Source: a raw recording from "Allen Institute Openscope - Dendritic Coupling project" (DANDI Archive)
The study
Awake head-fixed mice, free to run on a wheel, watch a screen while a dual-beam two-photon mesoscope records two depths of visual cortex at once. The project asks whether coupling between apical dendrites and cell bodies depends on how well visual input matches predictions.

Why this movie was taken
It is one of many recordings, not chosen for what it shows, and may be uneventful. Female mouse 647715 (Rbp4-Cre;Camk2a-tTA;Ai93, 153 days), primary visual cortex; layer 5 pyramidal neurons express GCaMP6f, which brightens as calcium rises. Left: nominal depth 6 µm, aimed at apical dendrites. Right: 330 µm, aimed at cell bodies. A bright cell can ghost at the same spot in the other panel. Blank screen 0-9.8 s, then regular Gabor-patch sequences ('rotate' block, no violations) to 50.1 s: four 0.3 s images and a 0.3 s blank, repeating every 1.5 s. Running averages 0-2 cm/s throughout. Motion-corrected and denoised by the authors; 3 raw frames (9.5 Hz) averaged per frame, about 0.31 s each, so single images are barely resolved. Contrast is fixed over time but set separately per panel, gamma 0.7. Scale not recorded; view may be rotated or mirrored.

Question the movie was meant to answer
Does calcium activity in either plane change over time, and does any change relate to the visual stimulus or to activity in the other plane?

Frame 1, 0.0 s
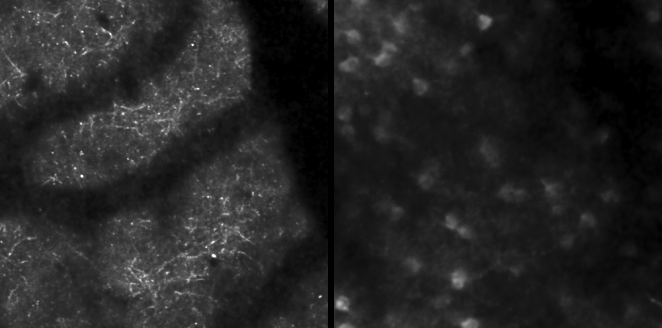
Layer 5 pyramidal neurons are being sampled at the two ends of their main axis: the apical tuft just under the pia and the cell bodies several hundred micrometres below. In other work, somata integrate mainly basal, feedforward input, while tufts in layer 1 gather feedback and contextual input. Tuft calcium can come from local NMDA or calcium spikes or from back-propagating action potentials, and somatic GCaMP6f mostly follows spiking. The coming Gabor sequences, regular and so predictable, will probe whether the two compartments are active together.

In the shallow plane, thin branches and bright puncta, probably tuft segments and dendrites cut in cross-section, fill islands of tissue between broad dark bands, most likely pial vessels that hold no indicator and absorb light. The deep plane is also dim beneath part of the large dark area, as expected if a vessel shadows the cells below. There, scattered somata differ in brightness; a touching pair and a brighter neighbour stand out in the close-up.

The screen is blank and the mouse is nearly still, so this is a baseline for spontaneous activity. One frame cannot separate raised calcium from stronger GCaMP6f expression or better focus, nor link any branch to its soma.

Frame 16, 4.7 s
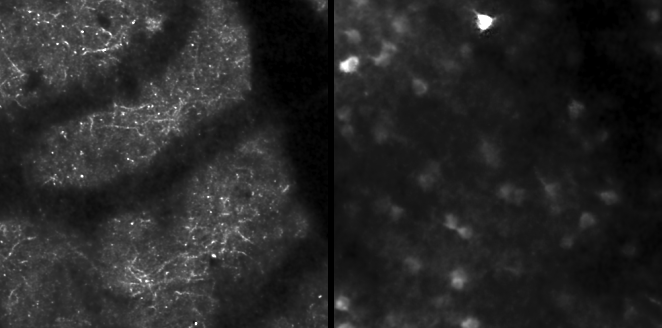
With the screen still blank, individual layer 5 neurons are firing spontaneously in brief, scattered bouts rather than as one population. A soma near the upper left edge bursts at 0.9 s. One cell of the touching pair brightens by 1.6 s and largely fades by 3.2 s. By 2.2 s a soma farther right lights up with its attached process, as does another in the upper left. By 4.7 s the upper-left-edge soma has fired again, and the top cell is very bright. This fast rise and fall over a second or so fits GCaMP6f reporting short spike bursts, not changing expression or focus.

The tuft is active too. At 2.2-2.5 s three separated lengths of middle-island branch flare together with the right-hand soma and are back near baseline by 3.2 s, probably a dendritic or back-propagated event in one neuron whose tuft crosses the plane several times. One coincidence cannot show that. An upper-left branch has a slightly stronger case: it brightens at 1.3 s and again at 4.7 s, each time a frame after the upper-left-edge soma, as expected if spikes invade its tuft. The hazy patch nearby at 4.7 s matches the bright top soma's position, so is probably its ghost.

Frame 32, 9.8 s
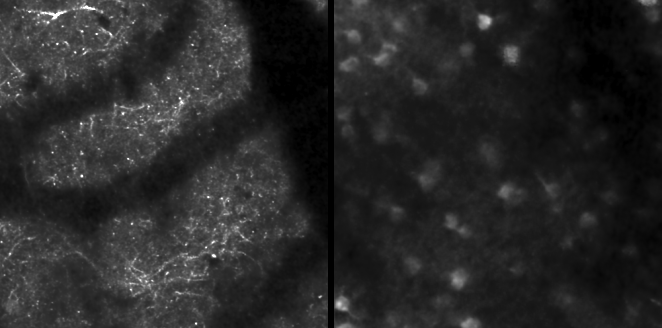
Layer 5 firing stays sparse and keeps moving from cell to cell through the rest of the blank period. The two brightest somata fade by 5.7 s, the left one nearly to its resting level, while a cell at lower right has its own brief transient and is much dimmer by 6.3 s. A central soma fires at about 7.6 s, and the top cell brightens again at 8.8 s, probably a second burst. By 9.8 s a nearby soma that was almost invisible has lit up, suggesting low resting calcium before it fired.

Tuft events are also short and local. At 5.7 s, alongside the lower-right cell, middle-island segments other than those of 2.2 s flare; they are gone by 6.3 s, and small pieces light at 7.3 s. At 8.8 s the upper-left branch brightens for a third time as the upper-left-edge soma rises weakly, which strengthens that candidate pair. The strongest event peaks at 9.8 s, when one long upper-left branch brightens while most neighbours do not. It is already raised at 9.5 s, a frame before the newly active soma. That fits one neuron with a tuft spike leading its soma, or faster indicator kinetics in a thin branch, but nothing shows they connect.

The Gabors start only about now, so these events cannot be called visual responses.

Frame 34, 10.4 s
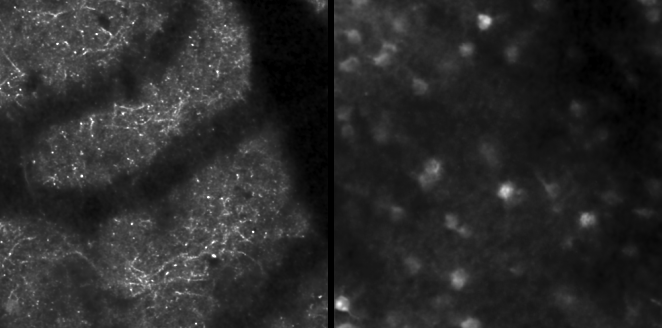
As the first Gabors appear, a different set of layer 5 neurons becomes active. The upper cell of a touching pair left of centre, barely visible at 9.8 s, lights up by 10.1 s, its darker middle probably the nucleus, which largely excludes GCaMP6f. The central soma, already raised before onset, and the one to its lower right climb through 10.4 s. This near-synchronous rise within about 0.6 s of onset fits visual drive plus the indicator's lag. However, similar bouts occurred on the blank screen, so only repeats can separate response from chance.

The earlier events end: the upper-left tuft branch dims by 10.1 s and is near baseline by 10.4 s, while the soma that lit with it also fades, mostly after 10.1 s. Their overlapping decay is compatible with one cell, since thin dendrites usually clear calcium faster, but does not establish it. No comparable tuft flare accompanies the new somatic activity; those cells' tufts may be quiet or outside this thin plane.

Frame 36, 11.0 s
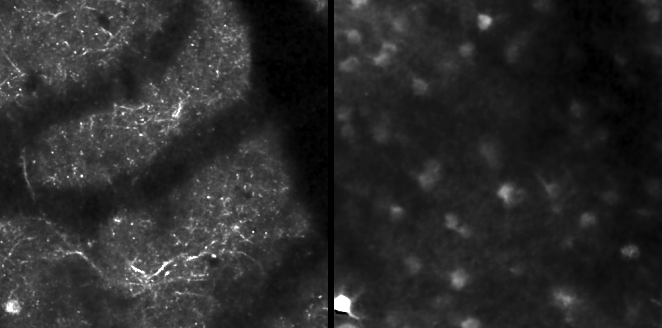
A powerful burst in one layer 5 neuron is now accompanied by the widest tuft activation so far. The soma at the lower-left edge, modest at 10.4 s, saturates the display by 10.7 s, which suggests many spikes in quick succession. In layer 1, a few segments brighten at 10.7 s. By 11.0 s long branches flare in the lower island and along its left side, with shorter pieces in and beside the middle island. The round patch at the lower left of the shallow plane matches the bursting soma and is probably its ghost.

The bursting soma is not the only possible source. A much dimmer soma low in the field, right of centre, also rises at 10.7 s and peaks at 11.0 s with the branches, and a second cell farther right joins at 11.0 s. Spikes back-propagating from any of these could recruit dendritic calcium spikes, but nothing traces the branches to a soma, and several neurons could contribute.

The upper cell of the pair and the lower-right cell have already faded by 10.7 s. This turnover within the first sequence argues against one shared onset response; later sequences must show whether it repeats.

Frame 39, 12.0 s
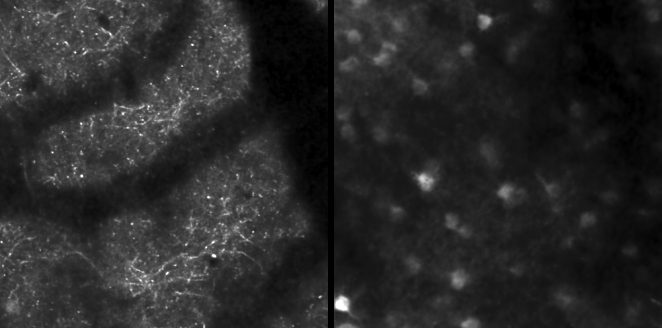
The large tuft event is ending, while the lower-left soma keeps its calcium longer. The V-shaped branch in the lower island and the branches to its left stay bright or strengthen at 11.3 s, then drop sharply by 11.7 s and are only faintly raised at 12.0 s. The lower-left soma is still saturated at 11.7 s and only begins a slow fall by 12.0 s, and its probable ghost fades with it. The dimmer low soma right of centre instead falls with the branches, losing well over half its rise by 11.7 s, so its time course fits them better. Thin dendrites clear calcium faster than large somata, so the edge soma is not excluded. The middle-island segment and a short piece above the V already dim by 11.3 s, so the tuft flare probably combined several local events or neurons.

Meanwhile the lower cell of the touching pair left of centre fires, rising abruptly between 11.7 and 12.0 s, about 0.7 s into the second Gabor sequence. Its upper neighbour, active early in the first, shows no comparable return. Neither cell therefore repeats a sequence-locked response so far, and no new tuft flare accompanies this burst.

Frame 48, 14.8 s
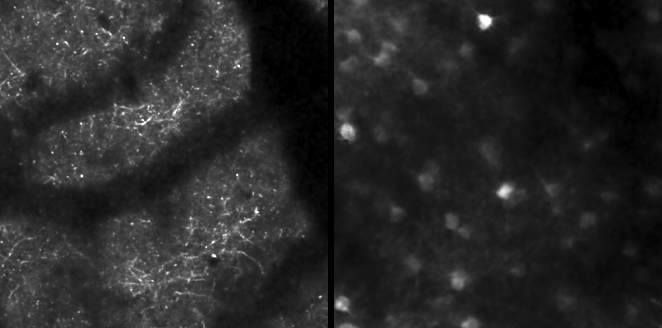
Layer 5 activity now includes a possible pairing between the planes, seen twice. By 13.2 s the central soma is climbing as segments in the middle island flare together, and both stay bright to 13.6 s. A dim soma at the right edge brightens at 13.6 s too. The segments are much dimmer by 13.9 s, although the central soma stays raised. At 14.8 s both brighten again, with the soma stronger and the same segments involved. Spikes back-propagating into this neuron's tuft could explain this, but so could the right-edge cell, or separate cells sharing input. These segments are not the longer middle-island branches that flared at 2.2 s, and they were quiet in the 5.7 s event.

The two events begin about 0.4-0.5 s after the third and fourth sequences started, suggesting possible stimulus locking. No equivalent tuft flare followed the second sequence's onset, so two repeats are weak evidence.

Other cells follow their own timing: the touching pair's lower cell and the lower-left soma lose most of their signal by 12.6 s. The top soma bursts to saturation by 14.5 s, and a left-edge cell fires abruptly at 14.8 s, as a short lower-island branch brightens.

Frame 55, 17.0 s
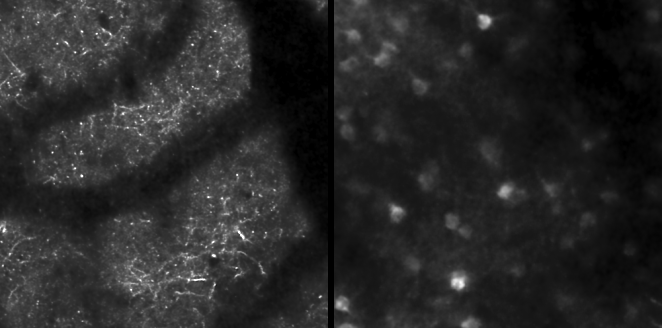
The possible link between the central soma and the middle-island tuft weakens here, because it does not visibly repeat. The segments stay bright at 15.1 s and drop sharply by 15.4 s, while the soma fades more gradually. About 0.6 s into the fifth sequence, at 16.4 s, the segments show no new flare and the soma no clear rise. The two earlier coincidences therefore look more like intermittent or spontaneous events than a reliable Gabor response, though a small, brief one could be missed.

After a quiet second or so, two other layer 5 neurons, left of and below the central soma, brighten abruptly between 16.7 and 17.0 s, near the end of the fifth sequence. Several separated lower-island segments flare in the same frame, as does a bit of tuft at the left edge. One neuron's tuft crossing the thin plane repeatedly could produce this pattern, as could several neurons sharing input. Soma and tuft rise within one frame, so which led is unresolved.

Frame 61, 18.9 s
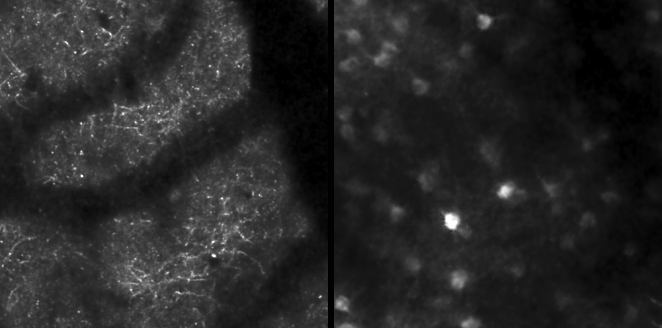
Layer 5 passes through a lull, then two neurons fire together. The left and lower somata from the last bout fade after peaking at 17.3 and 17.0 s, and no new strong somatic burst appears during most of the sixth Gabor sequence, from about 17.3 s. This argues against reliable drive by every sequence. The lower-island tuft does not act as one unit: its short bright segments dim by 17.7 s just as a neighbouring curved branch, dark until then, lights up; it is dark again by 18.3 s. No imaged soma bursts with that branch, so it probably belongs to a neuron whose soma is out of view, or is a local dendritic event.

Between 18.6 and 18.9 s the upper cell of the touching pair below and left of centre jumps to saturation, probably a dense spike burst, and the central soma brightens too. The seventh sequence began only about 0.1 s earlier, leaving little time for a visual response. The central soma also rose within 0.6 s of the first, third and fourth onsets, which keeps a weak visual drive possible. Its bursting companion had shown no such events, so for that cell chance is the simpler reading. No clear tuft flare accompanies them, and the quiet middle island further weakens its proposed pairing with the central soma.

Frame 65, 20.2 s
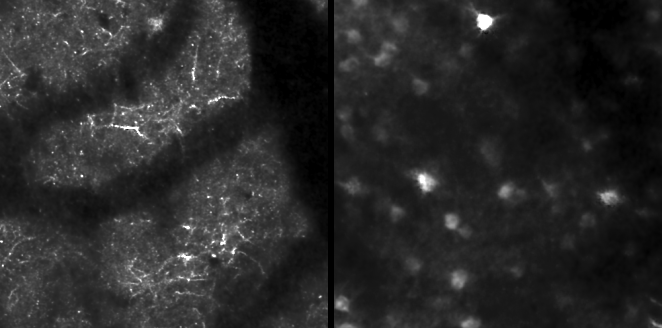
Layer 5 now has its most widespread co-activation across both depths for several seconds, and it comes late in the seventh Gabor sequence. The earlier pair fades first: the touching pair's upper cell falls steadily from 18.9 s, the central soma after 19.2 s. By 19.9 s the top soma is bursting while compact lower-island tuft pieces flare. By 20.2 s the top soma saturates with its processes visible, a soma left of centre and one at the right fire abruptly, and a left-edge cell brightens weakly.

In layer 1 the same three separated middle-island branches that fired with the right-hand soma at 2.2 s flare again, one of them already raised at 19.9 s. This repeat makes the right-hand soma the best candidate parent: one neuron's tuft crossing the thin plane several times would light these branches together. They are not the segments that flared at 13.2 and 14.8 s. The lower-island pieces rise before the left-of-centre soma and with the top soma, so their source is open, and shared input to separate neurons remains possible.

This surge spans the last image and the blank, so a late response or spontaneous activity could explain it. The hazy upper-left patch is probably the top soma's ghost.

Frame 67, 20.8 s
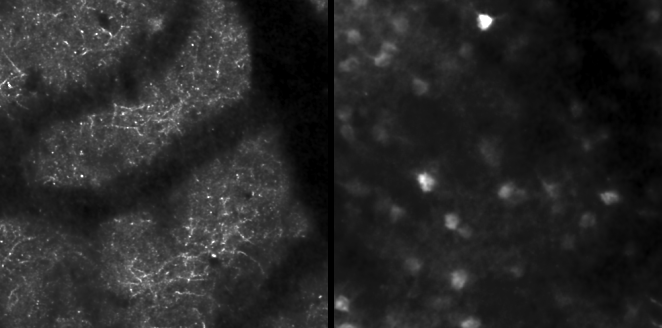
The late surge ends as the eighth Gabor sequence begins, with calcium leaving layer 1 well before the brightest cell bodies. Middle-island branches and the compact lower-island pieces drop together by 20.5 s and are near baseline by 20.8 s. Their similar decay in separate islands fits one brief, shared episode, but does not show that one neuron owns them all.

The top soma still saturates the display, though its processes and its probable shallow-plane ghost are dimmer by 20.8 s, so its calcium is probably already falling. The soma left of centre stays bright through 20.5 s and then declines, while the right soma falls sooner and the left-edge cell is nearly gone by 20.5 s. Different spike counts could explain these staggered decays.

No new soma clearly fires in the first half second of this sequence. Only small upper-left tuft pieces, including one at the left edge, brighten at 20.8 s, probably a separate local event with no obvious somatic partner.

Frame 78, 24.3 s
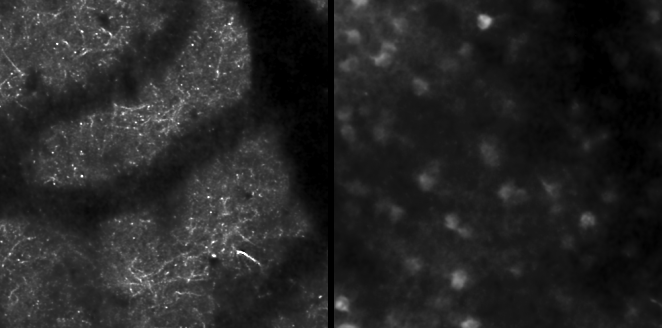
Layer 5 enters another lull, and the activity that breaks it moves through neighbouring branches of the tuft. Calcium drains from the late-surge somata at different rates: the right cell is near baseline by 21.4 s and the top soma by 22.1 s, while the left-of-centre cell keeps a small residue longer. The ninth Gabor sequence, from 21.8 s, evokes no strong tuft flare. Only a soma cut off by the upper-left edge brightens strongly, near its end at 23.0 s, arguing again against reliable drive by every sequence.

In layer 1, compact lower-island pieces flare by 23.6 s, about 0.3 s into the tenth sequence, and are fading when the neighbouring curved branch lights at 24.0 s; it is intense and on its own at 24.3 s. The same branch also fired in succession with its neighbours at 17.7 s, which supports separate units within this tuft field. A lower-right soma brightens modestly with it at 24.0 s, so back-propagation from that cell is possible. However, that soma was quiet at 17.7 s, so a local dendritic spike or a parent outside the plane fits at least as well.

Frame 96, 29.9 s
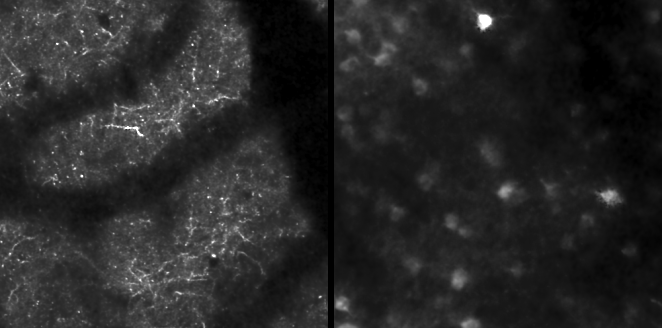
Layer 5 activity returns as two separate bouts, each pairing somatic bursts with a tuft flare. The curved branch has nearly faded at 25.2 s as the top soma bursts again, with no obvious tuft event. In the last part of the eleventh Gabor sequence, from 25.5 s, several upper-left tuft pieces rise together and peak at 25.8 s as a soma above centre fires. The branches are visible a frame before that soma, which would suit a tuft event leading the cell body, although a thin branch also reports calcium sooner. By 27.1 s the branches are near baseline but the soma is still slightly raised. The central soma then has two modest rises, at 26.8 and 28.4 s, each within about 0.6 s of a sequence onset, and a cell near the right edge fires briefly at 29.3 s.

From 29.6 s, about 0.3 s into the fourteenth sequence, the right-hand soma fires and the same three middle-island branches flare for the third time; by 29.9 s the top soma is saturated as well. These branches have now lit with every strong burst of the right-hand soma (2.5, 20.2 and 29.9 s), whereas the top soma was silent at 2.5 s and fired at 25.2 s without them. One neuron imaged at both ends is the likeliest explanation, though shared input is not excluded.

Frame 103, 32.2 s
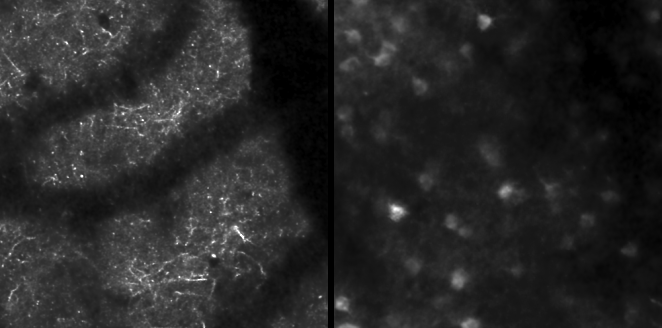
Layer 5 clears the last bout, then produces two small local events and a new somatic burst. The right-hand soma loses most of its signal by 30.6 s. Its candidate middle-island branches have already dropped by 30.3 s, faster than the soma, as expected for thin dendrites.

At 30.9 s, just after the fifteenth Gabor sequence begins, a faint soma beside the one above centre brightens modestly as a few tuft pieces at the middle island's left end light up; both are back down by 31.5 s. At 31.8 s a branch at the lower-left edge of the tuft field flares for a single frame with no somatic burst in view, so it is either a local dendritic spike or belongs to an unimaged cell.

By 32.2 s, in the last part of the sequence, the left soma that fired at 17.3 s bursts again, and several of the lower-island segments active then flare with it. They were already partly raised at 31.8 s, so the dendrite may have led. The repeat makes this soma a candidate parent, but the link is unproven. These events fall at different phases of the sequence, giving no general support for visual locking.

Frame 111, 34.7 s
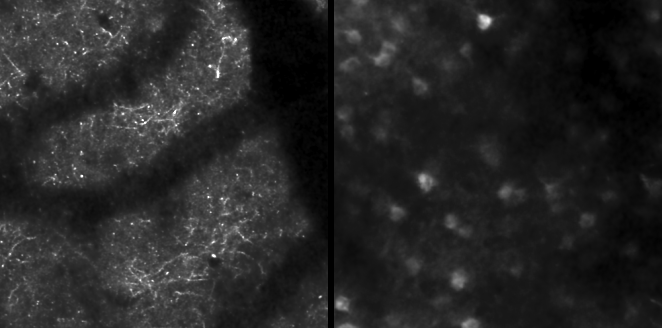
Layer 5 passes from one small bout to another, with the tuft and somata only loosely matched. The left soma holds its calcium through 32.5 s and is low by 33.1 s, whereas the oblique lower-island segment has already dropped by 32.5 s, as expected for a thin dendrite. By 33.7 s, as the sixteenth Gabor sequence ends, the top soma bursts again, without a middle-island flare. Some of the lower-island segments relight modestly in the same frame while the left soma keeps decaying, which weakens their proposed pairing.

During the seventeenth sequence, the lower cell of the pair left of centre rises by 34.4 s and strengthens by 34.7 s around a darker, probably nuclear, centre. The right-edge cell then lights up with its process as a hooked branch at the upper right of the middle island flares sharply. The middle-island segments that were active at 13.2 and 14.8 s brighten moderately over the same two frames, again with the right-edge cell, which was also raised in both earlier events. It therefore matches those segments better than the central soma, which is quiet here. The hooked branch was dark at those times, so it may belong to another neuron.

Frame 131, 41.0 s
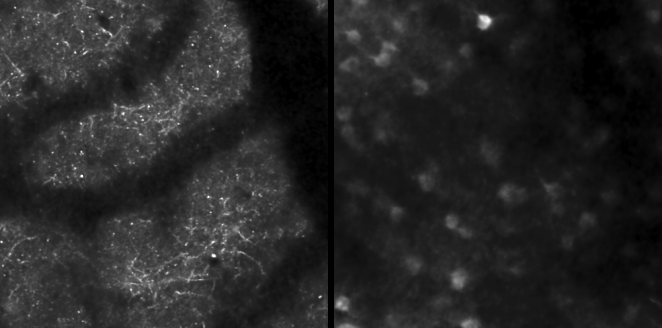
Layer 5 activity becomes sparser again, with single neurons firing in turn and one tuft branch flaring before any imaged soma. The top soma bursts again at about 35.0 s. The hooked branch, the right-edge cell and the left-of-centre soma are near baseline by 35.6 s. The left soma peaks at 35.3 s, around the start of the eighteenth Gabor sequence, but its candidate lower-island segments stay dark, another mismatch. The central soma has a clear transient peaking at 37.5 s, about 0.7 s into the nineteenth sequence, and settles by 40.0 s, while the middle island stays quiet, again weakening their proposed pairing.

At 39.4 s, during the last image of the twentieth sequence, the lower-island curved branch flares sharply and peaks at 39.7 s. The top soma only starts to rise at 39.7 s and is brightest at 40.3 s, when the branch has already fallen. This is the third flare of that branch, and the top soma was silent at the other two (17.7 and 24.3 s), so they are probably unrelated. A local dendritic spike or a parent outside the imaged plane fits better. By 41.0 s the branch is near baseline and the top soma is dimming.

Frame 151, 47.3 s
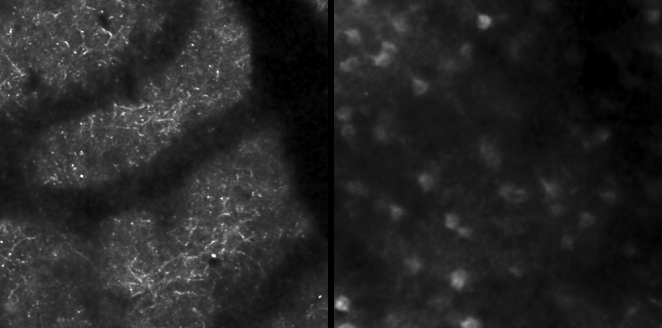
Layer 5 shows its clearest separation of tuft and somatic activity so far, then falls quiet. At 41.6-41.9 s, in the first half of the twenty-second Gabor sequence, several separated lower-island branches flare intensely while no imaged soma bursts with them; the top soma only begins a slow climb. They are the segments that fired with the left and lower somata at 17.0 s, and both are silent now. In other recordings tuft events were nearly always seen in the soma as well and rarely confined to one branch [PMC6974354], so a neuron whose soma lies outside the deep plane is more likely than a purely dendritic spike.

By 42.9 s the branches are near baseline, and the top soma and the left-of-centre soma active at 34.7 s burst together, with only a small lower-island piece brightening. At 43.5 s, about 0.7 s into the twenty-third sequence, the lower-left soma saturates, and its probable ghost returns. The V-shaped branch shows no flare like that at 11.0 s, further weakening their proposed pairing.

At 45.4 s a middle-island branch flares strongly for one frame as a small soma at the right brightens modestly. By 47.3 s both planes are near baseline. These events fall at different sequence phases, so they do not support general visual locking.

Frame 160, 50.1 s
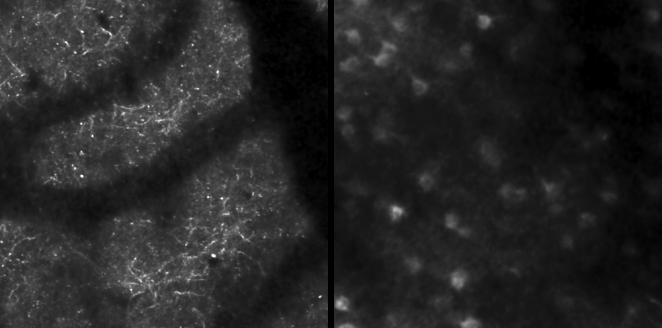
Layer 5 ends the recording with a strong middle-island tuft event, then a separate somatic burst. At 47.9 s, about 0.6 s into the twenty-sixth Gabor sequence, middle-island segments begin to rise, and by 48.2 s several saturate. They are the segments of 13.2, 14.8 and 34.7 s, and the right-edge cell lights up with its process by 48.2 s and stays raised at 48.5 s, as it was in all three earlier events. The repeat makes this cell their best candidate parent. The central soma, their first candidate, stays quiet.

The right-hand soma brightens weakly at 47.9-48.2 s, but its own three middle-island branches stay dark. A small somatic event failing to reach the tuft would fit other recordings, where about 40% of somatic events faded before the distal tuft [PMC6974354]. All are near baseline by 49.2 s. The left soma then fires by 49.8 s without its candidate lower-island segments.

Overall, both compartments are active in brief, sparse bouts, and at least two groups of tuft branches repeatedly fire with one particular soma each. Activity is no greater during the Gabors than before them, and events pooled over cells show no preferred phase. The central soma is a possible exception, because its rises all began within about 0.6 s of a sequence onset.

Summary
Layer 5 pyramidal neurons receive mainly basal input near their somata and contextual input in their apical tufts. Back-propagating spikes and dendritic calcium spikes can link these compartments, and GCaMP6f reports the resulting calcium. Here both depths stayed sparsely active throughout. On the blank screen, somata fired in turn (0.9, 2.5, 4.7, 8.8 s) and tuft segments flared (2.2, 5.7, 9.8 s). During the Gabor sequences, a lower-left soma and a dimmer low soma fired as long tuft branches lit (10.7-11.3 s), and several somata and tuft branches rose together at 20.2 s. Some bouts repeated a fixed partnership: three middle-island branches with the right-hand soma (2.2, 20.2, 29.9 s), and a different set of segments with a right-edge soma (13.2, 14.8, 34.7, 48.2 s). The compartments also separated: tuft branches flared without an imaged somatic burst at 17.7, 31.8, 39.4 and 41.9 s, and somata burst without an obvious tuft event at 12.0, 25.2 and 49.8 s. Lulls came between bouts, and most structures returned to baseline within seconds. The field ended much as it began, with one left soma still raised.

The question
The movie answers this partly. Calcium clearly changes over time in both planes: compare 0.0 s with 11.0 and 20.2 s. The planes are related. Shallow activity, with ghost positions left out, rises with somatic activity more closely than when one plane is shifted in time (correlation 0.43-0.45 against 0.15 or less for 95% of shifts), and two groups of branches follow one soma each. A whole-field relation to the stimulus is not supported: mean activity was similar on the blank screen and during Gabors, and somatic rises pooled over cells showed no preferred phase. One cell is a possible exception. The central soma rose in about eight of 27 sequences, always within roughly 0.6 s of onset (p about 0.003, a handful of cells tested). It also fired once as strongly on the blank screen, so this is suggestive only. Nothing physically traces a branch to a soma, so matched timing could still reflect shared input, and a violation-free block cannot test dependence on prediction.

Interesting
1. Two sets of branches in the same middle island behave as different neurons' tufts. One lit with all three strong bursts of the right-hand soma (correlation 0.85), the other in four events with the right-edge soma (0.78), and the two sets were unrelated to each other (0.04). I am fairly confident these are soma-tuft pairs; tracing the dendrites through a depth stack, or stimulating one soma, would tell.

2. The lower-island tuft often fired without an imaged soma. The curved branch flared at 17.7, 24.0 and 39.4 s, and a group of segments at 41.9 s that had accompanied the left and lower somata at 17.0 s was then alone. In other layer 5 recordings branch-specific events were about 3% of the total and tuft events were almost always seen in the soma [PMC6974354], so unimaged parents are likelier than isolated dendritic spikes. That is a guess until somata at other depths are imaged.

3. The central soma may respond early in some sequences and skip most, while the left soma's few bursts fell late in the sequence or near its end. Either could be selective but unreliable visual responses, or chance from few events. Averaging over the full block, and comparing Gabor orientations, would test this.

